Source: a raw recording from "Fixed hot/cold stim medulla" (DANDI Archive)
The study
The authors image neuronal calcium in live larval zebrafish by two-photon microscopy while the water flowing past is warmed and cooled, asking how medulla neurons represent hot and cold.

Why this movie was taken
It is one of many optical planes, recorded one after another, each during its own run of about the same 18 min temperature sequence. This is plane index 0 of fish 89 (7 days old, nac -/-; Elavl3-H2B:GCaMP6s), aimed at the medulla (hindbrain); neighbouring regions may be in view and nothing is labelled. Each small spot is a neuronal nucleus, brighter when its neuron is active. One grey panel, 0.893 µm pixels, 171 frames of 6.3 s (15 raw frames averaged), 0-1068 s; brief events are blurred. No motion or bleaching correction; fixed contrast, gamma 0.75; focus may drift and the image may be rotated or mirrored. Water (°C, approximate): 24.5 at start; 18.2 by 76 s; 25.0 by 100 s; 23.2 by 133 s; 30.7 by 157 s; 28.1 by 193 s; 34 at 212-220 s; 31.9 by 316 s; 17.4 by 409 s, held near 17.7 to 495 s; 25.1 at 536-625 s; 33.0 by 664 s, near 32.2 to 740 s; 25.2 by 803 s; 24.2 by 864 s; 17.7 at 920-968 s; 29.6 by 1006 s; 24.7 by 1049 s; 31.2 at the end.

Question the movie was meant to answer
Do nuclei in this plane change brightness with water temperature, and if so which ones, where and when?

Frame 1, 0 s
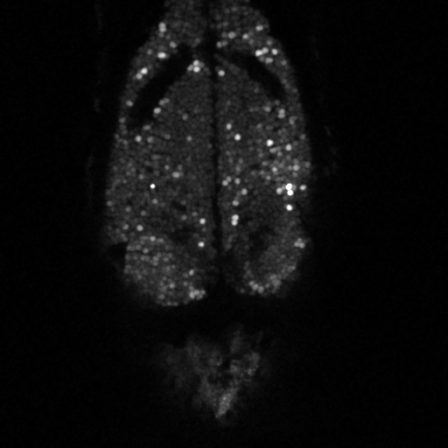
We are looking across both halves of the medulla of a live larval zebrafish, separated by a thin midline and packed with neuronal nuclei. Planes at other depths in the same fish show the narrow end continuing as a tapering column, so it is probably caudal, toward the spinal cord. The rounded lobes then form the rostral margin of the dorsal medulla, facing a gap that is probably the fourth ventricle. The nucleus-poor oblique bands widen at other depths and are probably neuropil. The dim patch beyond the lobes lies over the cerebellar region, has few distinct nuclei and remains unidentified.

In larval zebrafish, trigeminal and other somatosensory neurons detect temperature and send signals into the hindbrain, where circuits help turn heating and cooling into changes in swimming. Spiking admits calcium, which reaches the nucleus and brightens the reporter over seconds. The coming swings test which neurons follow warm or cold level, which respond to change, and whether they adapt.

At about 24.5 °C, the network is in its starting state: most nuclei are dim, while scattered single cells and small groups are bright beside the midline, laterally on one half and along the lobe ends. These may be tonically active neurons, or cells with high reporter expression or resting calcium. The two lobes are not mirror images here but look more alike at other depths, so the brain is probably tilted through the plane. No temperature preference can be assigned yet.

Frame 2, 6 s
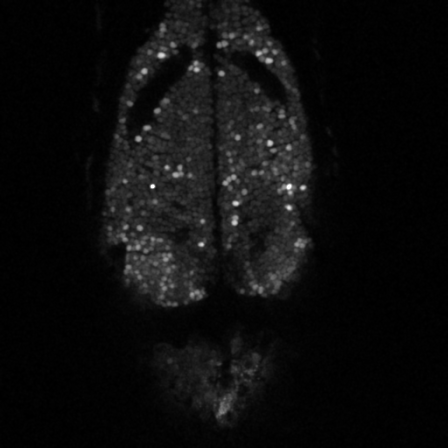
Within six seconds, and with the water probably still close to its starting temperature, activity has been redistributed among neurons rather than rising everywhere. Many nuclei in one rounded lobe at the wide end brighten together, while the opposite lobe changes much less. A small group partway along that same half also lights up, suggesting that neighbouring cells share input. Across the midline, one of the two brightest lateral nuclei dims sharply beside a partner that stays bright, and medial nuclei change in both directions.

A fall this fast fits calcium clearing from the nucleus after a burst has ended, so some cells bright at 0 s were probably caught mid-event rather than simply expressing more reporter. Other bright nuclei persist and could still be either. Spontaneous activity or a response to scan onset could explain the one-sided rise; a slight focus shift may contribute, since the separate patch also changes texture. This gives a sense of ongoing fluctuation against which thermal responses must be judged.

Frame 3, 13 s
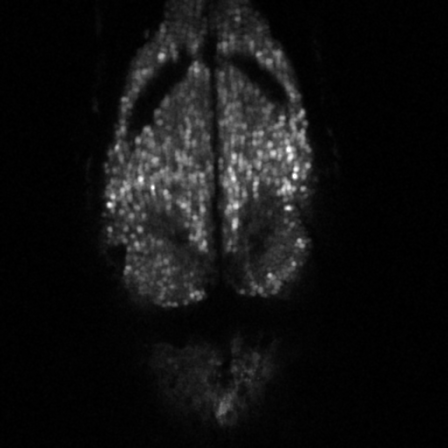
Neurons through much of the middle of both brain halves are now active together, a change in kind from the scattered, one-sided fluctuation at 6 s. Many previously dim nuclei brighten beside the midline and out to both lateral edges. The two halves gain about equally, each to roughly 1.6-1.8 times its level at 6 s. The lobe that burst at 6 s has meanwhile dimmed slightly, so that rise was a transient, and the two populations do not simply share one drive.

Many nuclei are stretched or doubled along the long axis, so the brain moved during this averaged frame. Movement can duplicate nuclei or bring in cells from another depth, so cell counts and single-cell identities are unreliable here. Smearing alone should dilute brightness, however, so much of the regional rise is probably real. A swim attempt or arousal, with motor and sensory feedback activity, could explain both the recruitment and the movement. The water has cooled by only about half a degree, and recordings of three other planes in this fish start the same sequence without such an event, so a spontaneous bout, or one triggered by scan onset, is more likely than a cold response.

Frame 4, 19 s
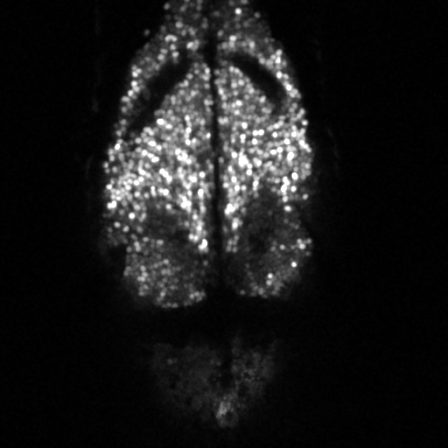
The recruitment that began at 13 s has become a near brain-wide, bilateral activation. Neurons through the middle of both halves, in the narrow end and in the lateral strips bordering the nucleus-poor bands now carry strong calcium signals. The half whose lobe burst at 6 s now shows the larger gain, nearly threefold over its level at 6 s against a little over twofold in the other. Nuclei are rounder again, so the tissue has largely steadied. Some of the gain is recovered sharpness, but the nuclei are also far brighter than in the mostly dim, still state at the start, so the rise is real.

It is selective: the rounded lobes gain only about a third, mostly in scattered cells, and the separate patch hardly changes, which argues against a uniform gain in illumination. Activity rising after movement fits a struggle or arousal event with widespread motor, sensory-feedback or neuromodulatory drive, while nuclear calcium and GCaMP6s lag the spiking by seconds. Such shared recruitment would mask any cold-specific cells. Whether it decays while cooling continues will help separate these.

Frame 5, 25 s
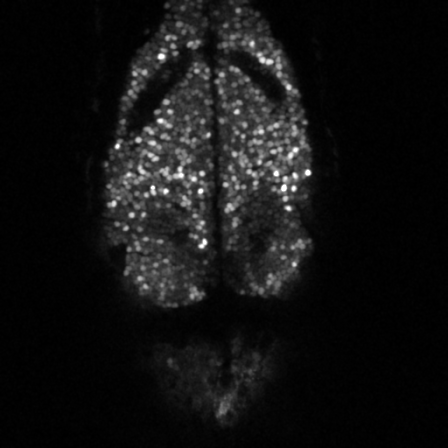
The shared activation is already collapsing. Across the middle of both halves, most of the neurons recruited by 19 s have dimmed together, most steeply in clusters near the midline. For nuclear GCaMP6s to fall this much in about six seconds, the common spiking had probably ended by around 19 s, leaving calcium to clear from the nuclei. The nuclei are still sharp and in place, so neither motion blur nor an obvious focus shift explains the loss.

The decline is uneven: scattered cells toward the wider part of both halves and in the lateral strips stay bright, suggesting longer firing, slower clearance or high resting signal. Neurons along the ends of the rounded lobes hold or brighten slightly, again differing from the main population.

A brief, bilateral surge after movement favours a struggle or arousal event over a steady response to falling temperature, although a transient cooling-onset response remains possible. Cells still bright when the water nears 18 °C are better candidates for cold coding.

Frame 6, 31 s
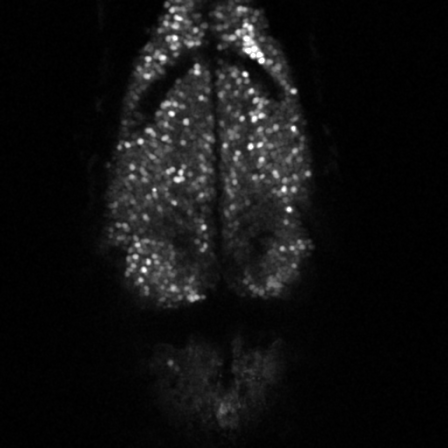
Activity has moved to the ends of the brain while the middle keeps quieting. Most neurons recruited across the middle by 19 s have faded further, consistent with calcium still clearing from their nuclei. Meanwhile neurons in the narrow end brighten on both sides, most strongly in a tight row of nuclei beside one nucleus-poor band. Scattered cells along the inner borders of both bands also light up, and the rounded lobe that flared at 6 s is active again while its partner changes little.

Simultaneous rises and falls rule out a general change in gain. Packed neighbours brightening together probably share input, and the lobe's second flare suggests a recurring, one-sided drive of its own, since the first came before any likely cooling. The narrow-end rise could be a delayed cooling response, a follow-on from the arousal-like event, or spontaneous; some stretched nuclei and altered texture there mean a slight tissue or focus shift may exaggerate it. Persistence or recurrence with later cooling would favour cold coding.

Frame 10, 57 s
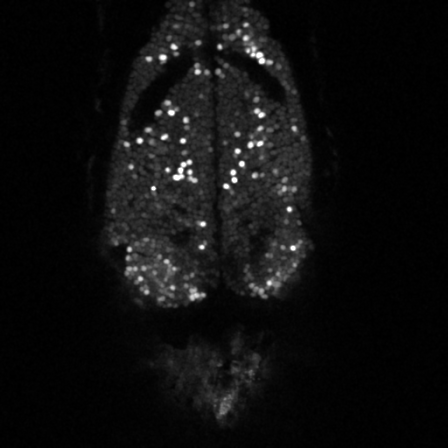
The network has split into a quiet majority and a small set of strongly active neurons while the water is probably still cooling toward 18 °C. Most nuclei across the middle and narrow end fall to a low, even level by about 38-44 s, completing the decay of the earlier arousal-like event. The tissue also shifted slightly early in this interval, so cells that changed then may be partly different cells.

After 44 s the tissue is steady, and active neurons are added one by one. A medial cluster in one half gains several members, and a roughly matching chain across the midline grows from two bright nuclei to about four. Gradual, bilateral recruitment without a new global surge fits cells with different cold thresholds, or a slow integrator, making these the best cold candidates so far. Slow spontaneous activity remains possible until rewarming.

The row beside the nucleus-poor band persists while its neighbours fade, so the broad narrow-end rise was transient. The flaring lobe also subsides as its partner's rim strengthens modestly.

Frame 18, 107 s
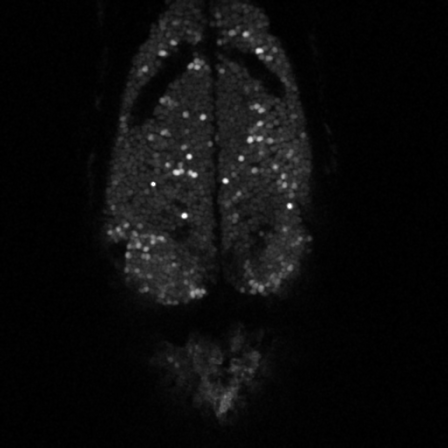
Neuronal activity peaks with the cold and falls as the water rewarms, strengthening the case for cold-driven cells. Around 75-82 s, near the 18 °C minimum, the medial groups found earlier are joined by neurons along the inner borders of both nucleus-poor bands, in the narrow end and in a column beside the midline toward the lobes; the often-active lobe brightens too. By 88-94 s many are already dimming. By 101-107 s, near 25 °C, the counterpart pair and the border cells of its opposite half have gone almost dark, as expected if cold drive stopped and nuclear calcium cleared. The other inner-border column and the medial cluster have only partly faded, so they either clear more slowly or also fire at intermediate temperature.

Some stretched nuclei at 75-82 s leave a movement-related contribution possible. The tissue also drifts by a micrometre or two as the water warms, which may exaggerate some losses, though the decline began before most of it.

Several scattered neurons stay bright, so they may be tonically active or slow to decay. A group at the lobe's lateral corner and isolated medial cells brighten by 101 s; these could be warming-responsive or newly brought into focus. Repeat cooling must separate cold from coincidence.

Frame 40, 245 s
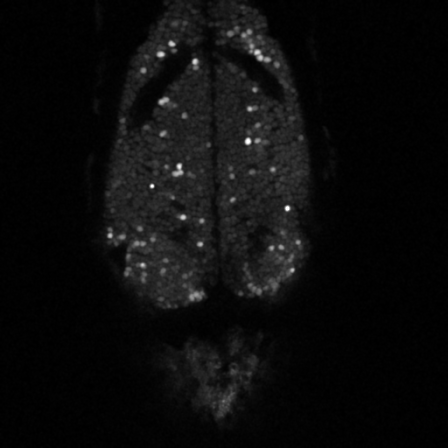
Heating recruits neurons in both halves, but briefly and together with movement. The broadest response accompanies the first heating: at 157-163 s, as the water reaches about 30.7 °C, nuclei are stretched by movement and cells brighten through the narrow end, along both nucleus-poor bands and beside the midline, then subside by 176 s. A smaller wave follows movement at 214 s, near 34 °C. Arousal or a swim attempt could therefore explain much of this.

One nucleus beside the midline, near the lobe, is a better heat candidate. It is dark through the cold and at 145 s, lights up at 151 s before the movement, fades by 176 s, and returns at 201-220 s with the second heating. Fading by 232 s, while the water is still near 33 °C, fits a response to heating that adapts. A caudal nucleus beside the midline instead stays bright from 182 to 245 s and may follow warmth itself.

Regions active near 18 °C also contain cells active in heat. The medial cluster splits: its pair nearest the midline fades by 220 s while a neighbour brightens, which would fit mixed tuning.

The plane is displaced at about 170-182 and 226-245 s, after each heating, so losses then are uncertain. The one-sided lobe flares at 132 s, near 23 °C, and more intensely at 220-226 s, so temperature level alone cannot explain it.

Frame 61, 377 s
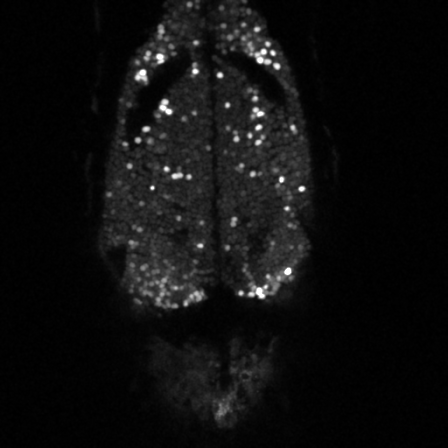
Cooling is now recruiting neurons on both sides, before the water is actually cold. Between 333 and 377 s, as it falls from roughly 29 to 22 °C, cells brighten along the inner borders of the nucleus-poor bands, in the narrow end, along the lateral strips and at both lobe rims, one rim ahead of the other from about 352 s. A brief, broader rise at 346 s comes with a small tissue shift and may be an arousal event, but the background is dim again by 358 s while the border and rim cells keep strengthening. Such an early start fits cells sensitive to falling temperature, or with graded thresholds, better than a response only near 18 °C.

The inner-border column and narrow-end row had been rising slowly since about 264 s, as the water eased down from 34 °C. One column member is bright through the warm period and dims by 377 s while its neighbours strengthen, so the column holds mixed tuning. The medial nucleus opposite, bright at 245 s, is lost by 308 s, keeping it only a tentative heat candidate.

The caudal nucleus beside the midline is a clearer warm candidate: it stays bright from 245 to about 352 s and then dims as its immediate neighbour brightens. Opposite changes in adjacent cells argue against a simple focus change. One lobe's interior is weakly active at 270-314 s and quiets by 333 s, so its activity is not simply cooling-driven.

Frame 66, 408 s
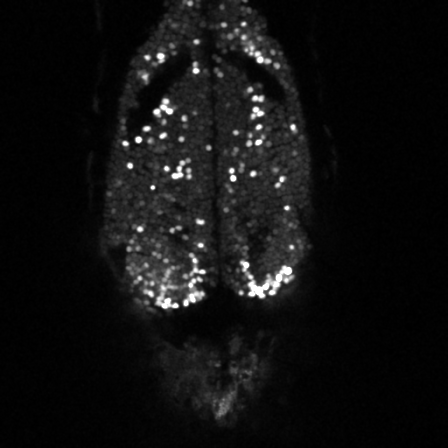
Cold neurons are now recruited steeply as the water approaches 17.4 °C, most of all along the rims of both rounded lobes. Activity builds along one rim by 390-396 s, while the other lobe and the inner edges of both join mainly after 396 s. This stepwise spread fits graded cold thresholds or local excitation among neighbours. The tissue is steady, so a plane shift is an unlikely cause.

The medial cluster regains members from 383 s, and its counterpart across the midline gains a bright pair by 396 s. Because both groups also grew during the first cooling, cold drive is now more likely than slow spontaneous activity.

Other neurons switch off: the medial heat candidate is nearly dark, a group lateral to one nucleus-poor band fades, and a small pair beside the midline is lost by 396 s. Some may prefer warmer or intermediate temperatures, others may respond to early cooling and adapt. The hold near 17.7 °C should separate responses to cold level from responses to falling temperature.

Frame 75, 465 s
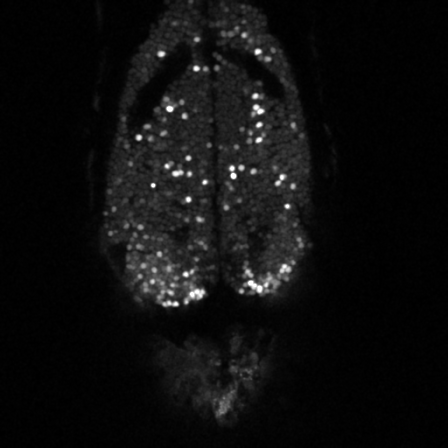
The steady cold is separating neurons that adapt from neurons that hold. The lobe rims are still being recruited at the start of the hold: activity climbs the inner edges of both lobes, peaking around 427 s, well after the water bottomed out. It then shrinks back, and by 465 s the last-recruited inner-edge cells are nearly dark while parts of the rims stay bright. Last on, first off fits a drive that rises and then wanes across cells with graded thresholds, perhaps through adaptation or inhibition, plus slow nuclear calcium; a local wave is also possible.

The narrow-end row and one inner-border group fade substantially, so they probably favour cooling or adapt. The opposite inner-border column, the medial cluster and its counterpart pair largely persist, making them the best sustained-cold candidates. Two medial nuclei brighten late, by 465 s, unlike the fading majority.

A small tissue shift between 427 and 440 s blurs some identities, but the lobe decline continues after it.

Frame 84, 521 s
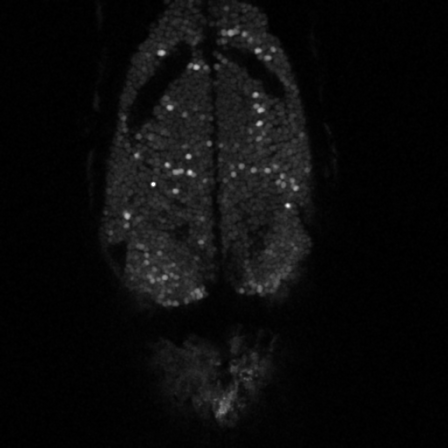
Rewarming releases the sustained-cold neurons. The inner-border column, the medial cluster and its counterpart pair stay bright through the hold and at 503 s, then fade together by 515-521 s as the water passes roughly 21-23 °C, the column to about half its signal and the pair to little above background. Holding at constant cold and falling with warming is what cells coding cold level should do, with the lag probably reflecting slow nuclear calcium clearance. A slow tissue drift during warming may exaggerate the last losses, but dimming was under way before most of it.

The lobes behave differently. Their rims keep waning during the hold and are near background by about 500 s, which supports adaptation. The interior of one lobe dips near 465 s, recovers by 484-496 s with different cells in the lead, and falls only when the water warms, so its population is cold-driven and sustained even though individual cells come and go. One medial nucleus also dims by 490 s, before rewarming, so it adapts.

A lateral group and a few isolated cells appear by 521 s; they could prefer warming or have shifted into focus. One medial nucleus stays bright throughout, suggesting tonic activity or high reporter signal.

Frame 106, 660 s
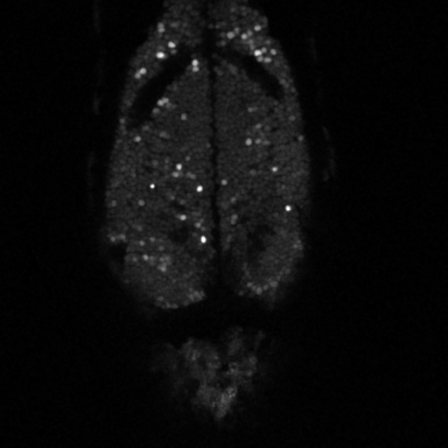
The cold-associated neurons fall silent with warming and recover partly once the temperature stops rising. The inner-border column, half faded at 521 s, is nearly dark by 534-547 s, and the medial cluster dims with it. Both regain some signal between 565 and 635 s while the water stays near 25 °C, and the column weakens again from 647 s as it heats toward 33 °C. This cycle suggests inhibition by rising temperature, with rebound or tonic firing between, rather than a pure cold-level code.

Neurons in the narrow end and lateral strips strengthen on both sides by 547 s and stay bright through the hold, so they may favour moderate warmth or fire tonically. A lateral-edge row active during the hold fades with heating.

Heating also switches cells on. The midline nucleus near the lobe that lit on both earlier heatings does so again: it is dark until 628 s, rises at 635 s, is intense at 641-653 s, near 29-32 °C, and is already weaker by 660 s. A second nucleus beside it and a group in one lobe's interior flare at 641-653 s. The plane still has its usual texture at these times and is displaced only at about 660 s, so refocusing does not explain the onset. Slight smearing at 641 s leaves a contribution from movement possible. Changes first seen at 660 s, including a small group along the opposite inner border, are less certain.

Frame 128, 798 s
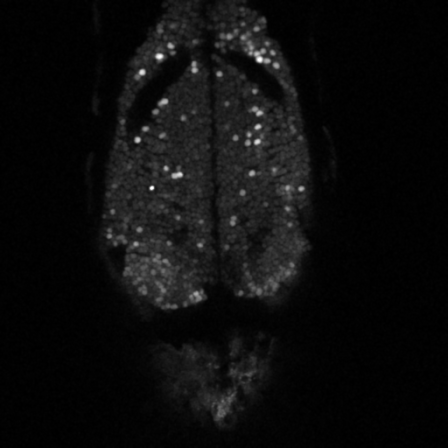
The inner-border column, medial cluster and narrow-end cells regain activity while the water is still held near 32 °C, so heat level alone does not silence them. The column is weak at 660-685 s, but the plane is displaced throughout that period, so part of the loss is cells leaving focus. As the usual plane returns by 697 s the column reappears, amid a brief, movement-associated rise in background nuclei at 704 s, and it stays bright at 729-754 s after that rise subsides. Adaptation of a heating-driven inhibition could explain this, but the displacement makes the inhibition itself uncertain.

Cooling probably adds drive: the column, medial cluster and narrow-end row peak around 773 s, midway through the fall, and several members weaken by 798 s near 25 °C, fitting sensitivity to falling temperature. A movement at 767 s may contribute to that peak. One lobe's interior fills in too, and both rims rise slightly, a faint echo of the earlier cooling.

Of the two midline heat candidates, one is dark by 685 s, while the plane is displaced. The other, the nucleus that lit on each heating, fades to 679 s, fires again at 691-704 s in the usual plane and is gone by 785 s as the water cools. Its waning near 33 °C therefore does not prove adaptation. The caudal nucleus beside the midline is bright again through the warm hold, in keeping with a warm-level signal. The opposite inner-border group stays bright throughout, so it is not heat-selective.

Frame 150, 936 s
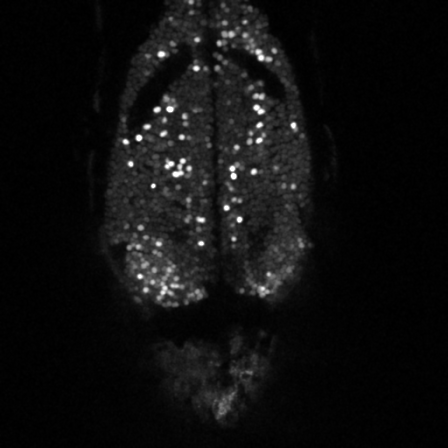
The third cooling again recruits the inner-border column, medial cluster and narrow-end neurons, so chance activity is now an unlikely explanation. These cells first decline between 798 and 867 s as the water settles near 24-25 °C, which weakens my suggestion at 660 s that they fire tonically there. From 892 s they brighten together, reach near full strength by 911 s and mostly stay bright at 936 s in the cold hold. An isolated bright nucleus in the same area changes little, arguing against a general gain or focus change. The cells probably combine cooling drive with a cold-level signal.

The counterpart pair is less specific: it fires at 823-842 s, pauses by 867 s, then returns with cooling. A lateral-edge pair does the reverse, flaring at 842-867 s and fading as the water cools.

During the hold, more neurons join on both sides of the midline toward the lobes, suggesting slow integration or local recruitment. One lobe's interior strengthens far more than its partner, so cold probably adds to its intermittent local drive.

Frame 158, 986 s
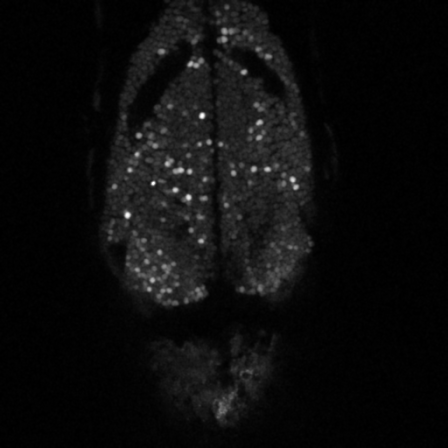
Rewarming again shuts down the cold-associated neurons, strengthening the case for a sustained cold signal. The inner-border column, its partners on the opposite border and the counterpart pair stay largely bright through the hold to 967 s, although the column's end nearest the narrow part of the brain weakens by 961 s. They then dim by 980 s, and steeply by 986 s as the water passes roughly 23 °C; the medial cluster loses members too. A small plane shift between 980 and 986 s may exaggerate this, but dimming began earlier, and the isolated steady nucleus remains bright.

One lobe's rim fades during the hold, consistent with adaptation, while the opposite lobe stays active until warming. Lateral neurons in the column's half flare at 961-967 s and subside by 980 s, probably a local event rather than temperature coding.

A medial nucleus and a small group near the narrow end brighten by 961 s, before warming, so they are not simply warm-driven. Scattered lateral cells that appear by 986 s are only tentative warming candidates.

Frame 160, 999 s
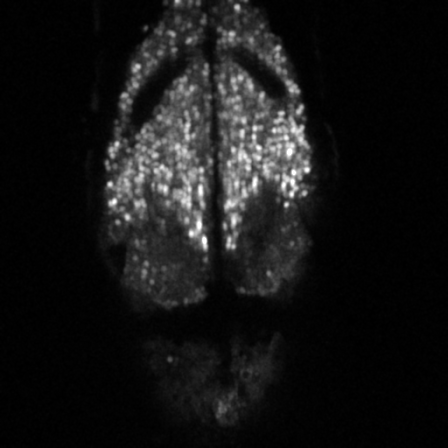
Neurons throughout both halves erupt into a second near brain-wide surge, probably a struggle or arousal event set off by rapid warming out of the cold hold. At 993 s, near 25 °C, neurons light up first across the lateral and medial middle of the half opposite the lobe that was active at 986 s, where mean signal is up about 40% against 15% on the other side. By 999 s the other half, lateral strips and narrow end have joined, both halves at more than twice their earlier level. Nuclei are only mildly stretched at 993 s and strongly so along the brain's long axis at 999 s, so recruitment precedes the clearest movement, as motor drive would; sensory feedback may then add to it, but averaged frames cannot resolve the order.

The lobe's interior dims instead, so illumination or gain is not the cause. Recordings of two other planes in this fish show the same kind of surge, with movement, at the same point of the sequence, so this phase of warming is a repeatable trigger rather than a coincidence. The 13-19 s surge came in slowly cooling water, and earlier heating here did not evoke one this strong, so temperature can trigger this state but does not specify it.

The tissue is displaced by 993 s, leaving cold-cell losses and single-cell heat tuning uncertain. The isolated nucleus I used as a steady reference dims then too.

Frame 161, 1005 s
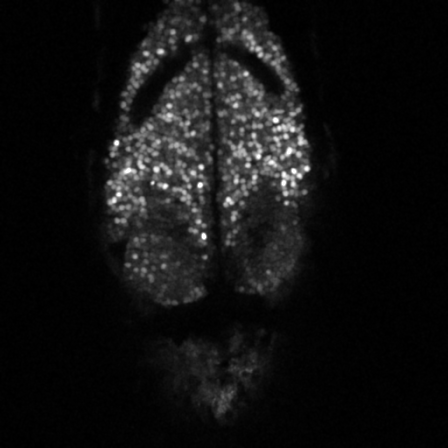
The surge is past its peak in the medial brain but lingers laterally. By 1005 s the nuclei are round again, so the movement has eased. Restored sharpness should make active nuclei look brighter, yet many neurons flanking the midline, especially toward the lobes, have dimmed on both sides. Shared spiking there has therefore probably weakened, leaving calcium to clear from the nuclei.

Neurons in the lateral middle of the half that led the surge stay strongly active. A lateral group in the other half and the strips bordering the nucleus-poor bands also remain bright, as do a few single cells beside the midline. Water is still heating, near 29.6 °C, so heat drive could be sustaining them, but longer firing or slow clearance after the struggle or arousal event would look the same.

The separate patch has changed texture and lost its one distinct nucleus, so the plane has probably shifted. The broad decline is more reliable than any single-cell change, including the extra nuclei now distinct in one lobe.

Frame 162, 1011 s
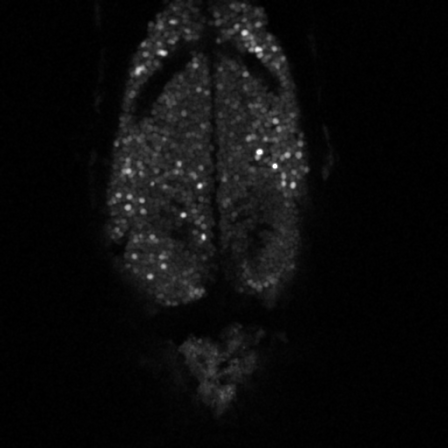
The second surge has now collapsed almost everywhere, including in the lateral neurons that outlasted the medial ones. Across the middle of both halves most nuclei are back at their level before the surge, only about 12 s after its peak. The first surge took longer, with many nuclei still raised 12 s after its peak. The water is probably still near 29 °C, so a sustained heat-level signal cannot explain most of that lateral activity, as I allowed at 1005 s. A response to the heating itself, or a brief struggle or arousal event, fits better. The shared spiking had probably ended around 1005 s or before, leaving nuclear calcium to clear.

A sparse set stays bright: scattered lateral cells in both halves, neurons in the narrow end, several in one lobe's interior and a medial nucleus beside the midline, the same one that lit on each earlier heating. Their survival argues against a general loss of signal. The separate patch has changed shape, however, and resembles its state after earlier heatings, so a recurring plane shift probably exaggerates the fall, and a few newly bright single nuclei are only tentative heat candidates.

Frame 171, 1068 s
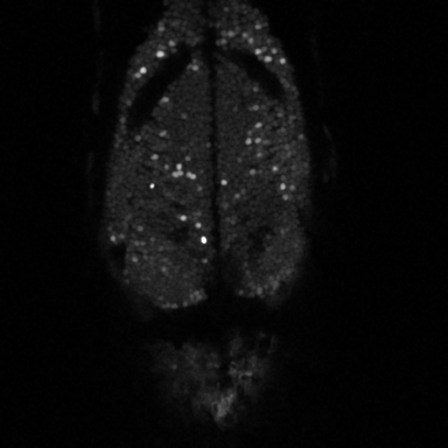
The cold-associated neurons regain only part of their activity as the water cools from about 29.6 to 24.7 °C. As the surge's remnants clear by 1030 s, the inner-border columns, medial cluster and narrow-end cells emerge, strongest around 1043-1055 s. The best column reaches only about half its brightness in the cold, much as it did during earlier stays near 25 °C, and the usual plane also returns at about 1043 s. This could be mild cooling drive, release from heating, or simply their level near 25 °C back in focus. The counterpart pair, which held through all three cold periods, stays dark, as a cold-selective pair should. One lobe's interior fills in slightly. The final heating then weakens the columns and the lobe interior by 1068 s, while the medial cluster largely persists.

The nucleus beside the midline near the lobe does the reverse: bright at 1011-1018 s, lost by 1037 s, rising at 1062 s and intensely bright at 1068 s, near 31 °C. It has now lit on every heating, and here, as at 151 and 641 s, the plane has its usual texture, so refocusing is an unlikely cause. It is the best heating-responsive neuron in the plane.

No surge has accompanied this rapid warming by 1068 s, so fast heating alone is not sufficient. The preceding long cold hold, or the state of the fish, probably mattered at 993 s. Mixed, adapting responses to temperature level and change remain the best overall reading.

